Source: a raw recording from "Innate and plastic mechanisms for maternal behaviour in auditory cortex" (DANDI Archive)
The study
Pups away from the nest emit ultrasonic distress calls, and virgin female mice can learn to retrieve them while co-housed with a mother and litter. The authors image calcium in excitatory or inhibitory neurons of female auditory cortex during tones, recorded pup calls and tempo-morphed calls, and ask how much of the cortex's sensitivity to calls is innate and how experience and oxytocin affect it.

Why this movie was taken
It is one of many recordings made at stages around first retrieval, with behaviour tested every 12 hours. Mouse NV50 (C57BL/6), a co-housed virgin still classed as naive, was imaged 24 h before she first retrieved. Prototypical calls (those with the most common interval between syllables; 71b, j6a and 61f in the session name) were played; sound times are not stored. One grey panel shows in vivo two-photon imaging of a calcium indicator (not named) in excitatory neurons; cells brighten as calcium rises with firing. The excerpt is 232 frames over 59.14 s, about 0.26 s apart, from a 1220-frame recording; 0 s is the excerpt's start. A 3-frame (0.8 s) running mean and slight smoothing blur brief events; motion and bleaching are uncorrected. Contrast is fixed; scale unknown; the view may be rotated or mirrored. Nobody chose it for its content, so it may be uneventful.

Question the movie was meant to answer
Do excitatory neurons change brightness while prototypical calls are played at this stage, and if so, which cells and when?

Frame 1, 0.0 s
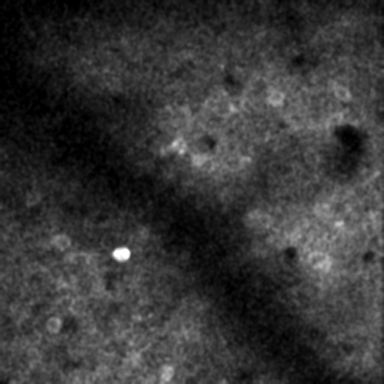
The excitatory neurons of this auditory cortex appear to be mostly at resting calcium. Several show as faint rings, because the indicator fills the cytoplasm and is largely kept out of the nucleus, and they barely outshine the surrounding neuropil, the mesh of dendrites and axons that gives the diffuse glow. The broad dark diagonal band is probably the shadow of a surface vessel whose blood absorbs light; the smaller dark holes are likely vessels in cross-section or unlabelled cells. One compact body is far brighter than any ring and filled throughout. It could be a strongly active neuron, but also an overfilled, unhealthy cell or autofluorescent material; only a change over time would favour activity.

When a neuron fires, voltage-gated channels admit calcium, and the indicator brightens within a fraction of a second and fades more slowly. Pup-call syllables typically repeat several times per second, so here a response should appear as one summed rise per call. In other work, such responses depend on the balance of excitation and inhibition, which oxytocin and maternal experience can shift. This female has not yet retrieved, so the recording probes what her cortex does beforehand. A single frame gives only a baseline and cannot separate evoked from spontaneous firing.

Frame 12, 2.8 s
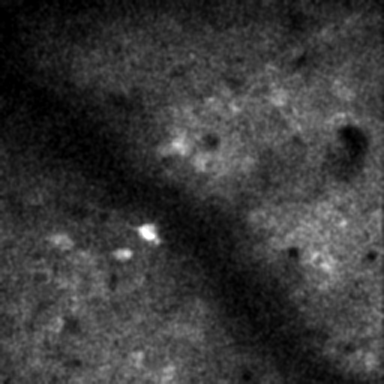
Two neighbouring excitatory neurons are active at different times. The compact bright cell loses most of its excess signal over the first 1.5 s, then levels off still above the resting rings, which keep their brightness. This fits a calcium transient ending as firing slows, pumps and exchangers clear calcium and the indicator releases it. The change makes autofluorescent debris or a static overfilled cell unlikely, so this is probably an active neuron whose burst began before the excerpt.

A second neuron, beside the vessel shadow, is barely visible until 1.8 s, lights up by 2.3 s and is far brighter by 2.8 s, with short stubs that are probably the bases of its dendrites. The tissue shifts slightly by the end, but too little to explain this; calcium is probably accumulating over several spikes. Most other cells show no comparable rise, so firing is sparse. Without sound times, a call response and spontaneous firing remain equally possible.

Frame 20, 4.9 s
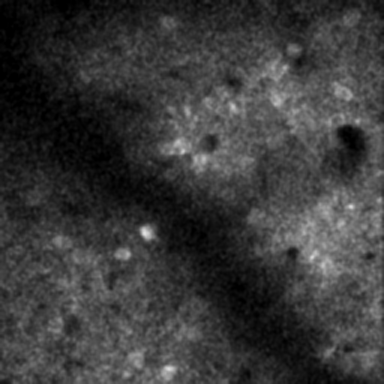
The neuron beside the vessel shadow is probably recovering from its burst: its calcium signal falls progressively from about 3.1 s to 4.9 s, and the dendritic stubs fade with it, though the soma still outshines most neighbours. A decline over about two seconds fits calcium extrusion and slow unbinding from the indicator after firing slows. The neighbouring compact cell also dims, without a clear new transient.

Across the vessel shadow, a faint soma brightens to a peak near 3.8 s and then fades slowly, while a thin beaded process beside it, probably its dendrite, is clearest at 3.6 s and lost by about 4.1 s. The soma's quick rise and slow fall look like a weak calcium transient. The process vanishes sooner, and another soma beside a small dark hole appears by 4.6 s as some rings sharpen, so the brain probably also moved slightly in depth. On the compact cell's side, a soma far from the shadow brightens between 3.8 and 4.6 s and dims again by 4.9 s, which favours a brief burst. No clear population-wide response emerges.

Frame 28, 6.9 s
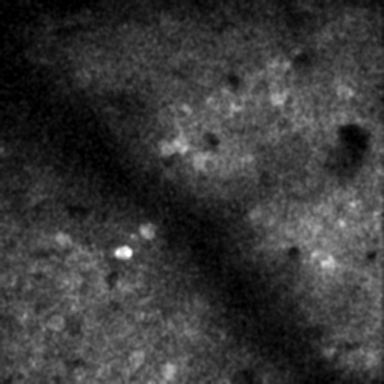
Excitatory neurons on both sides of the vessel shadow fire in turn. Across the shadow, a ring-shaped neuron that was faint at 4.9 s brightens by 5.1 s, peaks near 5.6 s and has lost most of its signal by 6.7 s. A straight process, probably its dendrite, shows briefly during the rise. A small bright spot with a thin process, probably a dendrite cut in cross-section, follows nearly the same time course. Their synchrony could reflect shared input, perhaps a call, or chance. A faint soma near the ring fades over the same period, so a depth shift may contribute, but a neighbouring ring stays steady, which favours real firing.

On the compact neuron's side, the soma far from the shadow that flickered near 4.6 s brightens again, peaking near 6.4 s, and fades by 6.9 s. The compact neuron itself brightens sharply between 6.1 and 6.7 s. This second rise strengthens the case that it is an active neuron firing in repeated bursts. Its neighbour beside the shadow ends lower than it began, so these cells are not firing together.

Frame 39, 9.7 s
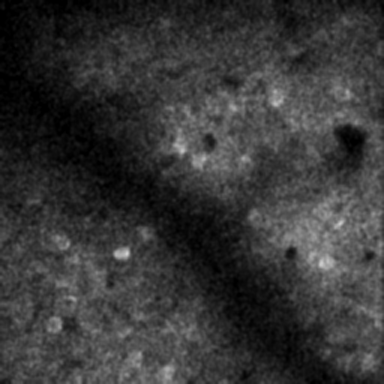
Two excitatory neurons across the vessel shadow probably fire within the same half second. One, near the shadow's edge and invisible at 6.9 s, stands out as a ring at 7.4 s and is almost gone by 8.7 s. The other, in the cell cluster farther from the shadow, brightens over the same step and fades more slowly. The fast rise and slower decay suit brief firing followed by calcium clearance; their near-synchrony could reflect shared input, such as a call, or chance.

The compact neuron stays high, peaks at about 8.2 s, then declines to 9.7 s. This second event is therefore longer than a single brief burst, with renewed firing probably adding calcium before clearance takes over. Its neighbour beside the shadow is now nearly back to the neuropil level.

A thin ring near the compact neuron appears only around 7.9–8.2 s, while a nearby dark hole becomes less distinct, so a depth shift may explain it. Most cells remain quiet, and no population-wide response is evident.

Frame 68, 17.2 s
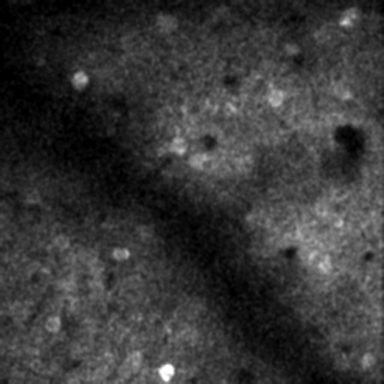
Excitatory neurons keep firing one after another, and a different set is active by the end. On the compact cell's side of the vessel shadow, a soma far from the shadow brightens briefly to about 12.0 s. The ring-shaped neuron there then flares, peaking near 12.5 s, together with a thin process, probably its dendrite. Its nucleus stays dim, as expected for healthy indicator expression. Most of the excess is gone by 13.3 s, fitting a short burst followed by calcium clearance, but the cell fires again, less strongly, near 15 s.

The compact neuron dims, brightens modestly again near 13.1 s, then falls by 15.9 s. At its lower level, its centre looks dimmer than its rim, further weakening the overfilled-cell explanation.

Across the shadow, the ring at the shadow's edge that fired near 7.7 s lights up between 15.6 and 15.9 s, peaks near 16.4 s and is already fading by 17.2 s. From 16.6 s two widely separated cells brighten, the stronger being the soma that fired near 12 s. Steady neighbours and vessels make a depth shift an unlikely main cause. A shared drive, possibly a call, could link these late events, but their onsets are staggered and most cells remain quiet.

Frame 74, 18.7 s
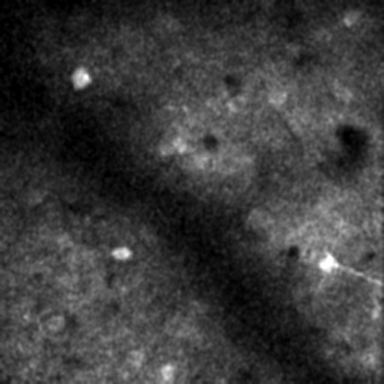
Three widely separated excitatory neurons fire almost together, the closest yet to a coordinated event. The cell at the shadow's far edge dims to 17.9 s, then brightens again at 18.4 s. The compact neuron across the shadow rises over the same step. A third soma, beside a small dark hole, brightens slightly by 18.4 s and becomes intense by 18.7 s, along with a long process, probably a dendrite. Spikes spreading back into a dendrite open calcium channels there, which could explain why the process lights up with the soma. Farther out, a segment near its end brightens slightly earlier; it could carry local synaptic input or belong to another cell.

Meanwhile the neuron that brightened by 17.2 s on the compact cell's side stays bright until about 17.9 s, then fades. Dark vessel profiles change subtly, suggesting a depth shift that may add to the fading, but it is unlikely to produce three such strong rises. Shared drive, perhaps a call, is plausible, but most cells stay quiet.

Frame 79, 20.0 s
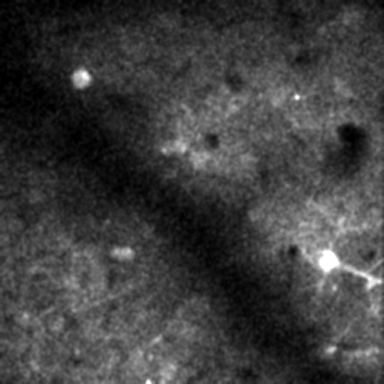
The excitatory neuron beside the small dark hole keeps a high calcium load, probably through sustained firing. Its soma brightens further by 18.9 s and stays saturated, so its true peak and any early decline are hidden. From 19.5 s its main process thickens and forks, while finer branches become visible around the soma. Back-propagating spikes could be raising calcium through the dendrites. One fork points toward the distal segment that brightened earlier, making it more likely to belong to this cell.

A depth shift contributes, because the quiet background tissue itself changes most around 20 s: separate thin processes and small bright spots emerge across the field at 19.5–20.0 s as a ring and other somata fade and vessel profiles change. These scattered neurites need not signal a population response.

The compact neuron dims, mostly after 19.2 s, through calcium clearance, a shift out of focus, or both. The cell at the shadow's far edge dims to about 19.5 s and then recovers by 20.0 s, through new firing or because the shift brings it into better focus. The three neurons have therefore diverged after their near-synchronous rise.

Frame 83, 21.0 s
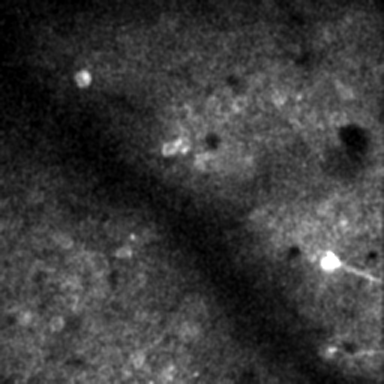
The neuron beside the small dark hole keeps a high calcium load, its soma still saturated at 21.0 s, so any early recovery stays hidden. Its finer branches and the fork fade mostly between 20.2 and 20.7 s, while the main dendrite thins but remains visible. Calcium can clear quickly from thin branches because of their high surface-to-volume ratio, but a depth shift is the simpler main explanation: unrelated thin processes and a small bright spot also fade as ring-shaped somata sharpen and the dark hole profiles change. This reversal weakens my earlier suggestion that back-propagating spikes drove the branches' appearance; many probably just entered the focal plane.

Across the vessel shadow from this neuron, a soma dims mainly by 20.5 s, through clearance, focus or both. A ring pair on the neuron's own side brightens, but sharper focus may account for this. The round soma at the shadow's margin stays bright. No clear new coordinated response emerges.

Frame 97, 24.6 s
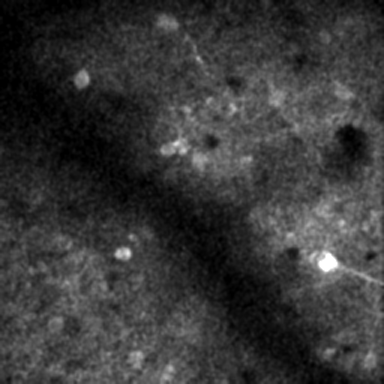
The round soma at the shadow's margin brightens again to a peak near 22.0 s, then falls below its 21.0 s level by 24.6 s. Renewed firing followed by calcium clearance is possible, but the tissue moves in depth a second time just then: the quiet background departs most from its usual appearance near 22 s and largely returns by about 24 s. The ring pair on the same side follows this course, staying bright until about 23.3 s and dimming after that, so sharper focus could explain much of it and the two need not share drive.

The soma across the shadow, at the compact neuron's place, recovers from near invisibility at 22.8 s, appearing by 23.3 s and brightening to 24.6 s, probably with new firing. From 24.3 s the faint soma far from the shadow lights up again with its beaded process, as it did near 3.6 s, which makes it likely that the process is its dendrite and that the cell fires, though focus could add to it.

The intense neuron is still saturated. Its bright area shrinks by about a fifth by 24.1 s and partly regrows by 24.6 s, so this is not a clear recovery. No population-wide response is evident.

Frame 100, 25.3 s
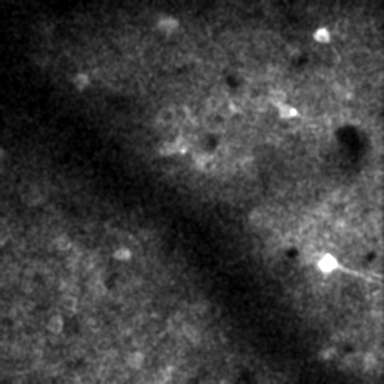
Two excitatory neurons on the intense neuron's side of the vessel shadow probably begin firing together. One, far from the shadow, is barely visible at 24.8 s, clear by 25.1 s and bright by 25.3 s, when a thin curved process, perhaps its dendrite, shows nearby. The other, near the large dark vessel profile, rises over the same steps, and its brightest spot sits at one edge, possibly a dendrite base or an overlying process. Shared input, perhaps a call, could align them, but two cells can coincide by chance.

Activity does not rise everywhere: the soma across the shadow, the round soma at its margin and the ring pair all dim, through calcium clearance, focus or both. A depth shift probably contributes, since the beaded process vanishes while its presumed soma persists, and the intense neuron's fork reappears as nearby dark holes sharpen. That neuron's saturated area is no longer shrinking, which weakens my suggestion of early recovery.

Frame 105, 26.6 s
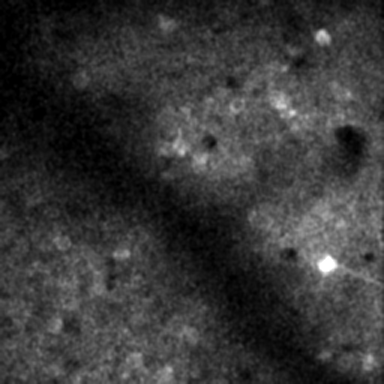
The two excitatory neurons that rose together are now losing signal together, so their shared activity was probably brief. The one near the large dark vessel profile brightens across its soma at 25.6–25.9 s, then drops until little but its edge spot outshines the neuropil at 26.4 s, and even that is weak by 26.6 s. The neuron far from the shadow stays bright to about 26.1 s and then dims, still clearly above its surroundings. Similar timing keeps shared input plausible, but without sound times it cannot be tied to a call.

The first neuron's fall, mostly within half a second, is quicker than the roughly two-second declines seen earlier, so calcium clearance alone is an unlikely explanation. A depth shift probably contributes: the intense neuron's forked dendrite nearly disappears around 25.9–26.1 s and returns as one thin line, while a small ring sharpens elsewhere. The intense neuron's soma remains saturated throughout, so its calcium recovery is still hidden.

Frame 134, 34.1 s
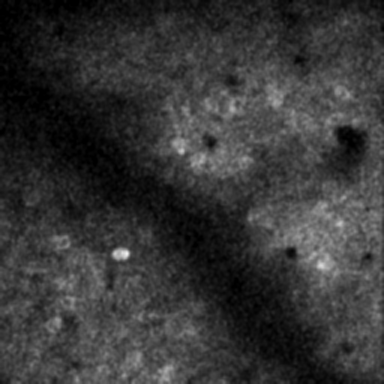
The excitatory neuron beside the small dark hole finally recovers from its long high-calcium state. Its soma is still intense at 27.9 s, falls clearly by 29.2 s and is back near its pre-burst level by 31.5 s, with its main dendrite much fainter. Clearance over several seconds fits a heavy calcium load after sustained firing stops, and argues against a permanently overloaded cell. The neighbouring holes sharpen somewhat, so a small depth shift may add to the loss. The active neuron far from the shadow also fades, mostly by 29.2 s.

As these cells quieten, the oval soma across the shadow, the compact neuron by its position, fires two separate bursts. It flares from 29.2 s to a peak at 30.0 s, loses most of that signal by 32.0 s, then rises again from about 32.5 s to a smaller peak near 33.3 s and is fading at 34.1 s. Each fall takes about two seconds, as in its earlier events, so a fresh volley of spikes, rather than slow clearance, keeps it bright. No other cell rises comparably, so this looks like single-cell firing, either spontaneous or narrowly call-selective.

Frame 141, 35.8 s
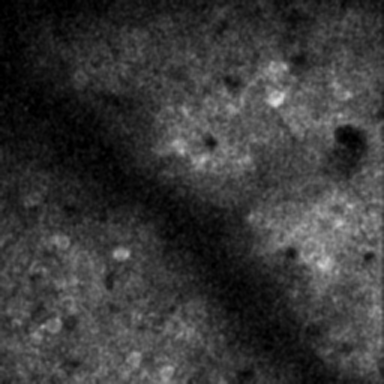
A single excitatory neuron, in the tissue between the small dark holes and the large vessel profile, fires a brief burst. Its soma is barely above the neuropil at 34.3 s, stands out sharply by 34.6 s and is brightest at about 34.8–35.3 s. It then loses much of that signal by 35.8 s, as expected when spiking slows and calcium is cleared. The abrupt rise in one soma, while its neighbours and the vessel profile barely change, favours real firing over a depth shift.

The compact neuron across the vessel shadow dims mostly by 34.8 s, so the firing behind its latest burst has probably slowed. The two cells are not firing together.

Next to the active soma, a fainter cell and a curved process emerge by 35.6 s. This is the ring-shaped neuron that fired near 5.6 s, and the distant small spot that rose with it then brightens weakly again now. The rest of the tissue changes little, so a second, weaker burst is more likely than a change of focus, and the repeat hints that cell and spot share input or are one neuron. One cell's burst could be a call-selective response or spontaneous firing.

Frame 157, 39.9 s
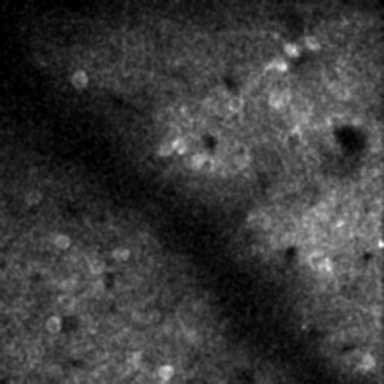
Excitatory firing quietens, then resumes in several separate places. The neuron that burst near 35 s has returned to its resting level by about 36.4 s and stays there, as expected if spiking has stopped and calcium is cleared. Its fainter neighbour peaks near 36.1 s, is still bright at 36.6 s and loses most of its signal over the next second. The compact neuron dims gradually.

By 39.2 s, two neurons on opposite sides of the vessel shadow brighten together: a ring-shaped soma at the margin, barely visible at 38.7 s, and another far from it. Both peak near 39.7 s. Steady neighbours favour firing over a depth shift. By 39.9 s, three compact bodies light up in a row beside a small dark hole, the nearest being the fainter neighbour joined to its curved process. They could be co-active neurons, or parts of one dendrite crossing the focal plane. Other fine processes sharpen at that step and the quiet background changes too, so a depth shift probably contributes. Shared input, perhaps a call, could link the two onsets, but they are staggered and most cells stay quiet.

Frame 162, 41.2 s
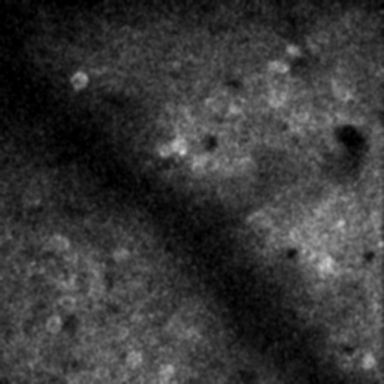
The ring-shaped excitatory neuron at the shadow's margin probably fires a second burst. Its calcium signal sags from 39.9 to 40.7 s, then climbs sharply by 41.0 s and further by 41.2 s, while a thin process, perhaps its dendrite, appears faintly beside it. The nucleus stays dim, so the rise is confined to the cytoplasm. The neuron across the shadow that brightened with it near 39 s fades alongside it at first, but keeps falling when the ring rebounds. Their first events therefore run in parallel, so a brief common input remains possible, but no drive sustained in both is evident.

The three compact bodies in a row stay bright until about 40.5 s and then fade together, the outermost almost vanishing by 41.2 s. The curved process is lost slightly earlier, and unrelated fine processes near the large vessel profile fade too, so a depth shift probably adds to calcium clearance. Two touching bodies near a dark hole on the ring's side brighten modestly by 41.2 s, through firing or focus. No population-wide response emerges.

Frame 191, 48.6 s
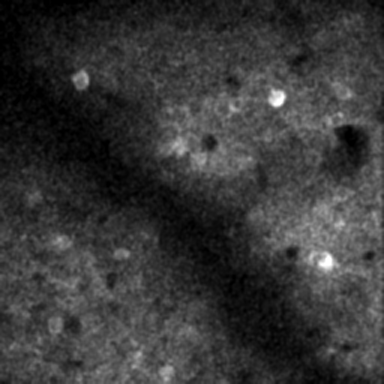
Three excitatory neurons on the same side of the vessel shadow fire repeatedly, each on its own schedule. The one between the small dark holes and the large vessel profile, at the place of the cell that burst near 35 s, flares to a peak near 42.0 s and has lost most of its signal by 43.8 s. It rises again as a ring at 46.1 s, is saturated by 46.3–47.1 s, then declines slowly and is still bright at 48.6 s. Further spikes probably slow that decline. Its return to near baseline between bursts argues against an unhealthy, overfilled cell.

The neuron beside the small dark hole, which held its signal for so long after 18.7 s, fires again. Its soma and the same dendrite brighten by 45.1 s and peak near 45.6 s; most of the excess is gone by 47.4 s, and a smaller burst follows near 48.4 s. Its long calcium load therefore did not leave it silent.

The ring-shaped neuron at the shadow's margin peaks near 41.5 s, fades into the background by 43.8 s and rises again from 48.1 s. These last two rises could share drive, perhaps a call. Fine processes sharpening at 46.1 s suggest a small depth shift, too slight to explain such strong somatic changes.

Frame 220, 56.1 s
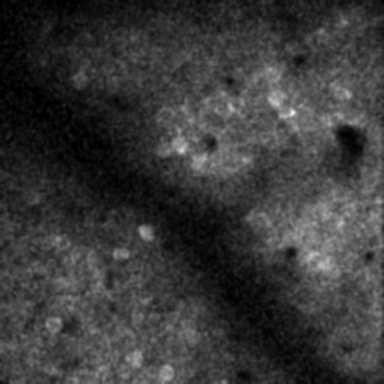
The three excitatory neurons active at 48.6 s quieten together, and firing passes to the other side of the vessel shadow. By 49.9 s all three have lost much of their signal, so their firing has probably stopped. From 48.9 to 49.9 s the neuron beside the shadow, at the place of the one that burst near 2.8 s, goes from near invisibility to saturation. Short bright processes below the neuron by the small dark hole also appear at 49.2–49.4 s and fade within a second as the quiet tissue changes, so a depth shift probably reveals them. The shadow-side neuron outlasts that shift, which favours real firing. It dims to about 54.0 s, as calcium clearance predicts, then fires again to a smaller peak near 55.3 s and is falling once more by 56.1 s.

At 53.5 s its oval neighbour, the compact neuron, brightens briefly just as the ring-shaped neuron at the opposite margin returns. The ring peaks near 54.0 s, has lost about half its signal by 54.8 s and is nearly lost by 56.1 s. Shared input, perhaps a call, or chance could align these onsets.

By 56.1 s a small bright spot with a thin process appears beside the formerly saturated neuron, probably a dendrite that is active or has entered focus. Most cells stay quiet.

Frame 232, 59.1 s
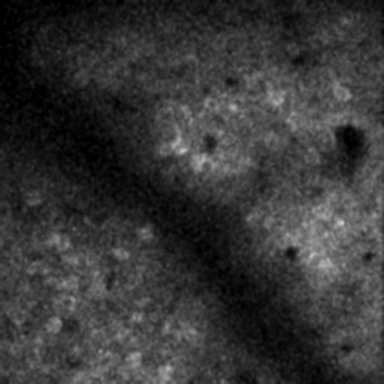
The excitatory neurons end the excerpt in a quiet phase, after two small events. The bright spot with its thin process peaks at 56.3–56.6 s, and a soma just beyond its bright neighbour, the ring-shaped neuron that fired near 5.6 and 36 s, brightens over the same step. Most of the spot's signal is lost by 57.1 s and the soma's by 57.6 s. The distant small spot that rose with this soma before brightens weakly with it again, and the quiet tissue is nearly unchanged, so a short burst is more likely than a depth shift. A small ring beside the large vessel profile, distinct around 57.6 s, and a sharpening ring nearby leave room for a slight change of focus. The ring-shaped neuron at the shadow's far margin then brightens weakly, peaking near 58.1 s.

Across the vessel shadow, the neuron beside it fades from about 56.8 s until it only modestly outshines the neuropil, as expected if late firing stopped and calcium was cleared. Its compact neighbour dims less.

Over the excerpt, individual neurons clearly fire, but in sparse, staggered bursts. Without sound times, this cannot separate call responses in this naive female from spontaneous activity.

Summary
Excitatory neurons in this auditory cortex are mostly quiet, and firing passes among a few of them. Each burst lets in calcium through voltage-gated channels, so the soma brightens within about half a second to a second, then usually fades over seconds as pumps and exchangers clear it. The compact neuron is already active at 0 s and fires again at 6.1–8.2 s, near 13, 18.9 and 24.6 s, and in two bursts peaking at 30.0 and 33.3 s. Its neighbour beside the vessel shadow bursts near 3, 50 and 55 s. From 18.7 s the neuron beside a small dark hole stays very bright, with its dendrite lit, recovers between 27.9 and 31.5 s, and fires again near 45.6 and 48.4 s. A neuron near the large vessel profile bursts at 35, 42 and 46.5 s, and the ring at the shadow's margin fires repeatedly, including near 7.7, 16.4, 39.7, 41.5, 48.6 and 54 s. The population ends quiet at 59.1 s. The tissue moves in depth most at 19–24 s and briefly near 40 and 49 s, which probably explains many of the fine processes that come and go.

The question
The movie answers this partly. Individual excitatory neurons clearly change brightness: the compact cell is intense at 0.0 s, modest at 17.2 s and bright again at 24.6 s, while the cell beside the small dark hole is intense at 24.6 s and near background at 59.1 s. Active cells lie on both sides of the vessel shadow, with no population-wide rise. The closest to coordination is three separated cells rising at 18.4–18.7 s, but onsets coincide no more often than when the cells' event times are shifted at random. Whether calls drive any of this cannot be decided, because sound times are missing. Other work found that responses to pup calls in virgins' auditory cortex grow during co-housing up to the onset of retrieval (PMC8387235), but one excerpt from one naive female cannot show what is innate or changes with experience.

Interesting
1. A few neurons fire repeatedly while most stay quiet. The compact neuron, the neuron beside the small dark hole and the one near the large vessel profile also fire repeatedly in another excerpt of the same field and stage, recorded with prototypical and non-prototypical calls. So activity is probably concentrated in a few excitable or strongly driven cells, in keeping with the sparse responses known in auditory cortex (PMC5830453). I am fairly sure of the repeats, but not of the cause. Traces aligned to sounds, with silent trials, would show whether these cells are spontaneously active or call-responsive; tracking them past first retrieval would show whether they persist.

2. The neuron beside the small dark hole keeps a high signal for about ten seconds, far longer than most bursts. Sustained firing is likely, but slow clearance or calcium buffering by the indicator could prolong it. Its recovery and two later, shorter bursts argue against permanent damage. Saturation hides its dynamics. Unsaturated imaging with targeted electrical recording would separate spiking from slow clearance.

3. Distant cells sometimes rise nearly together, at 18.4–18.7, 25.1–25.3 and 39.2 s. The random-shift comparison gives no sign of more coincidence than chance, though one short excerpt could miss weak shared input. One pairing is more suggestive: a ring-shaped neuron and a distant small spot rise together near 5.6, 36 and 56.5 s, through shared input or because the spot belongs to the same cell. Imaging several depths would settle that, and would also separate firing from depth shifts, which can change the signal of small structures within a few microns (PMC7318612).

